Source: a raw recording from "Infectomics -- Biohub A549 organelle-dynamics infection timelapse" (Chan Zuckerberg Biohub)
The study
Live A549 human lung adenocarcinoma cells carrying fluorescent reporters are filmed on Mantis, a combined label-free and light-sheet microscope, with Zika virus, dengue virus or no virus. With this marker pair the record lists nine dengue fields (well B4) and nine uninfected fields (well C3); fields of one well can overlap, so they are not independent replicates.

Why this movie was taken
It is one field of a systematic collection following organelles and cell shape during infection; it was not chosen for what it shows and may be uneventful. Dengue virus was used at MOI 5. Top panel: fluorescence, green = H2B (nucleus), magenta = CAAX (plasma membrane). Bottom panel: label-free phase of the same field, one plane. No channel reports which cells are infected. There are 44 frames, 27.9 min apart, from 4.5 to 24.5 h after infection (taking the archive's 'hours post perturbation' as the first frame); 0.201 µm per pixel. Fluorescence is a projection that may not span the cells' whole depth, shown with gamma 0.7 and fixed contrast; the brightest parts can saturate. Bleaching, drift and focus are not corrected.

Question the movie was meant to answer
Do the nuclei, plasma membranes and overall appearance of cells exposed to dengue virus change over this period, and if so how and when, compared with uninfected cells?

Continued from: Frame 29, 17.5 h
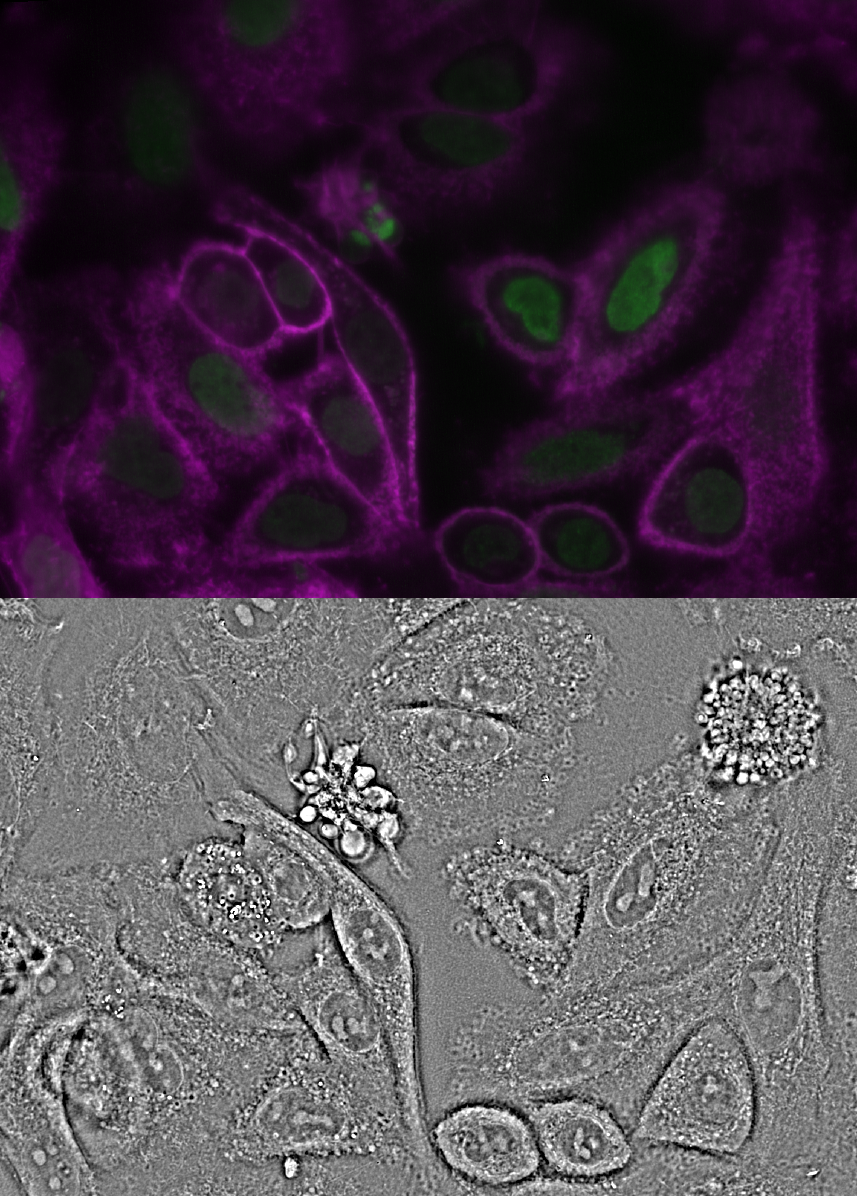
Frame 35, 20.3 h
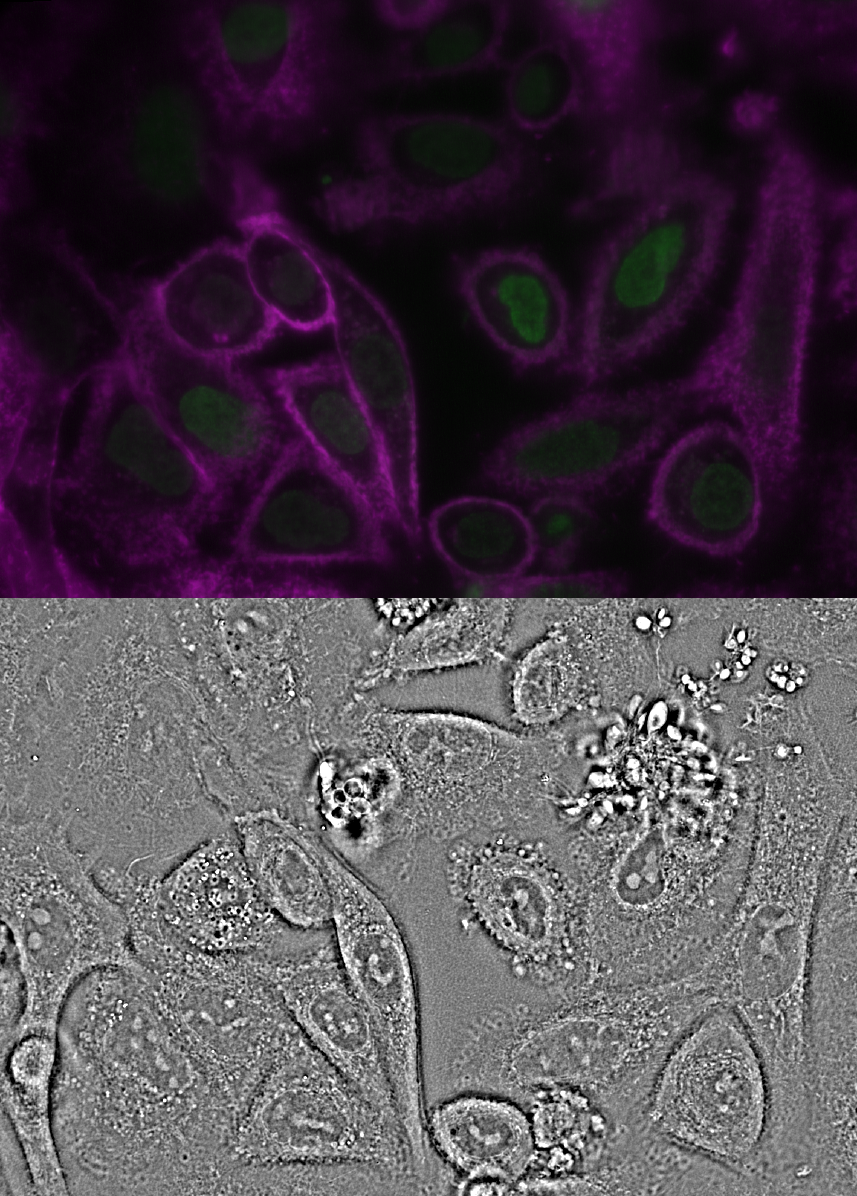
Cells are dying and dividing side by side, and retraction is spreading among the survivors. Of the two cells rounded below the gap, one kept an intact nucleus until 18.9 h, blebbed by 19.4 h, and by 20.3 h its chromatin had shrunk to a small H2B-rich mass, consistent with apoptosis. Its rounded neighbour survives, so retraction alone does not predict death. At the upper field edge a further cell, only partly in view, collapsed into refractile blebs by 19.4 h.

Small H2B-positive fragments near the collapsed binucleate cell at 18.0 h now favour apoptosis there, and its blebs lengthen and scatter as probable apoptotic bodies. The earlier apoptotic cell compacts and loses its chromatin signal, through degradation or displacement from focus.

Near the same upper edge, the upper of two apposed cells, flat with an even nucleus at 18.9 h, has rounded on retraction fibres by 19.4 h with its H2B in a metaphase plate. At 19.8 h two compact chromatin masses lie in two separate cells, and by 20.3 h both nuclei are even ovals, so it moved from plate to daughters within about half an hour. The gap-side daughter pulls away from its sister and gains small peripheral blebs, its nucleus still intact. Many other nuclei keep their nucleoli. Infection remains unidentifiable; uninfected fields also contain retracted cells with granular, blebbed margins, but no comparable deaths.

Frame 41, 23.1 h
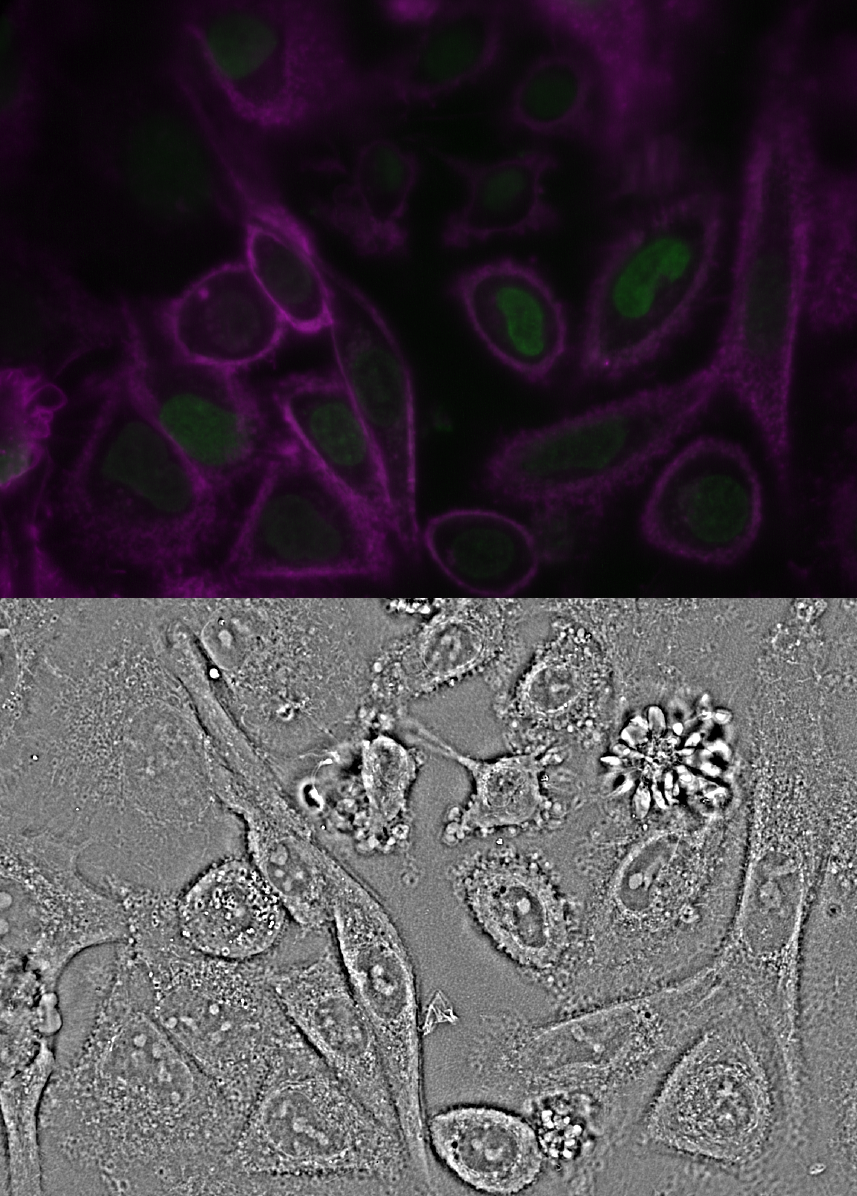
The sheet is still dividing amid the deaths. The flat cell between two apoptotic corpses, the lower partner of the apposed pair whose upper member divided earlier, had contracted, its H2B turning patchy, by 20.8 h. By 21.2 h it was a sphere on thick retraction fibres with a metaphase plate. The plate persists through 22.2 h, almost an hour at least, whereas the two earlier divisions with a visible plate each showed it in one frame only, perhaps because of slow chromosome alignment or a delayed spindle checkpoint; one cell cannot link this to virus. At 22.6 h the chromatin bar is smaller and lies toward one side of a flattening cell, with tiny H2B specks opposite, probably anaphase with the other set mostly out of focus, although lagging chromosomes are possible. By 23.1 h two small daughters with separate nuclei have moved apart, joined by a thin strand, either a cytokinetic bridge or a retraction fibre.

The upper sisters were also linked by a fine strand, probably a cytokinetic bridge, lost by 23.1 h. Both carry small peripheral blebs around intact nuclei, as does the gap-side daughter. Uninfected daughters can wear a similar fringe, so respreading explains the sisters' blebs without invoking death.

The corpse below the gap shrinks and loses most of its H2B signal, while the binucleate cell's remains compact. At the left edge, a flat cell with an even H2B-labelled nucleus at 22.6 h has become a blebbing, CAAX-rich mass by 23.1 h, another abrupt death.

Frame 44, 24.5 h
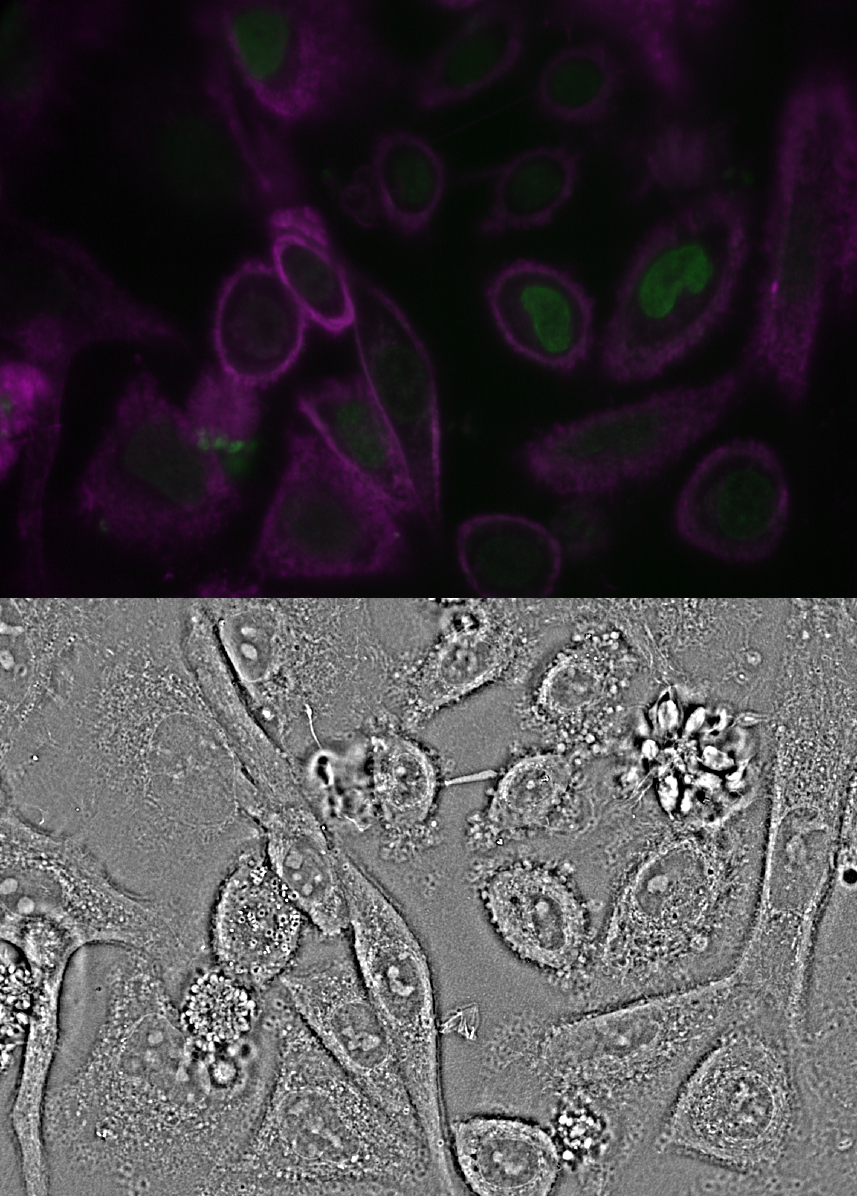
Another cell in the left-hand cluster dies by apoptosis, abruptly. It is still flat at 23.6 h, with an even nucleus and visible nucleoli. By 24.0 h it has collapsed into a blebbing ball on CAAX-labelled retraction fibres, its H2B compacted, and by 24.5 h its chromatin has split into a row of small clumps. Probably caspases cut its adhesions and activated actomyosin contraction, then dismantled the nucleus. As it detaches, the granule-bearing neighbour elongates and the surrounding sheet opens.

The latest daughters have become oval, with nucleoli reappearing in even nuclei. Their connecting strand persists, now straight and taut, which favours a cytokinetic bridge awaiting abscission, though a retraction fibre remains possible.

By the end, division continues beside increasing late death, while most survivors keep smooth nuclei and nucleoli. Deaths are spread across the field, weakening a purely local cause, and three uninfected fields reach the same hour dividing and without such corpses. That favours a cause particular to the dengue-exposed well, with the virus a likely one, but each condition is a single well and no dying cell is known to be infected.

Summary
A549 cells spread, adhere and divide as a loose sheet. Dengue is known from other work to replicate its RNA on ER membranes, which neither marker reports. Cycling continued throughout. One cell was finishing division at 5.0 h, another divided at 6.8-7.3 h, the outer cell of the cell-in-cell pair divided by 15.2 h, a fourth went from metaphase plate to two cells at 19.4-19.8 h, and a fifth had a plate at 21.2-22.2 h and daughters by 23.1 h. From about 10 h, some flat cells drew in to compact, CAAX-rimmed shapes, and by 20-24 h several survivors carried peripheral blebs around intact nuclei. The first clear death came at the left edge, with blebs at 11.0 h and compact H2B pieces at 11.5 h. Further cells had collapsed at 16.1, 17.1, 19.4 (two cells), 23.1 and 24.0 h. Collapse usually fell within one frame interval, with chromatin condensing or fragmenting where resolved, as in apoptosis. Most survivors kept their nucleoli.

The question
Partly. Cells formed a mostly flat, spread sheet at 4.5 and 8.2 h; some had retracted by 11.9 h, and retraction, blebs and corpses were prominent at 20.3 and 24.5 h. Nuclei changed mainly through mitosis or death; no shared nuclear change appeared in survivors. CAAX moved from spread, punctate surfaces toward outlines in retracting cells, probably through thicker cell margins, with focus contributing. The comparison separates these changes. Three uninfected fields, followed over the same hours, also contained dividing cells, retracted cells with sharp CAAX rims and granular margins, and lobed nuclei, so none of those is specific to dengue. None of the three showed a cell collapsing into blebs, whereas two other dengue fields did, with corpses widespread by 18.5-24.5 h. Late apoptotic death is therefore the feature that differs, and its absence from controls bleached alike makes light alone an unlikely cause. Virus-induced death is a reasonable reading, since dengue raised death of A549 cells in other work [PMC3817122], but it rests on one well per condition, fields that may overlap and differ in density, and no marker of infection. H2B dimmed almost equally in both wells until about 11 h, so that early loss is mainly bleaching and not evidence of infection.

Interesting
1. The granule-bearing cell seemed enclosed by its neighbour at 10.5-13.8 h, then lay outside it when the neighbour rounded for mitosis at 14.7 h. Some internalised cells are released alive in other lines [PMC10907354], and mitosis of the outer cell might be one way out. Confidence is low, because simple overlap fits; volumetric imaging with two differently labelled populations would test it.

2. The first daughters kept irregular nuclei long after division. The gap-side nucleus became smoother by 11.9 h but covered only about half the area of its sister's; the sister's nucleus smoothed by 12.9 h and was indented again by 23.1 h. Missegregation, faulty envelope assembly, unequal spreading or squeezing could explain this. Infection is not needed, as an uninfected cell kept a multilobed nucleus throughout. The shape is clear, the cause is not; lamin and centromere markers, followed from metaphase, would separate these.

3. Retraction and peripheral blebbing occurred without nuclear collapse, and one of two retracted neighbours below the gap died while the other survived to 24.5 h. Similar retracted cells persisted in an uninfected field without dying, so this may be an ordinary or tolerated state, perhaps with raised cortical contractility, rather than a step toward death. Confidence in the separation is moderate. A live caspase reporter, dengue antigen staining of the same cells afterward, and replicate wells of each condition would test whether infection or death commitment distinguishes them.

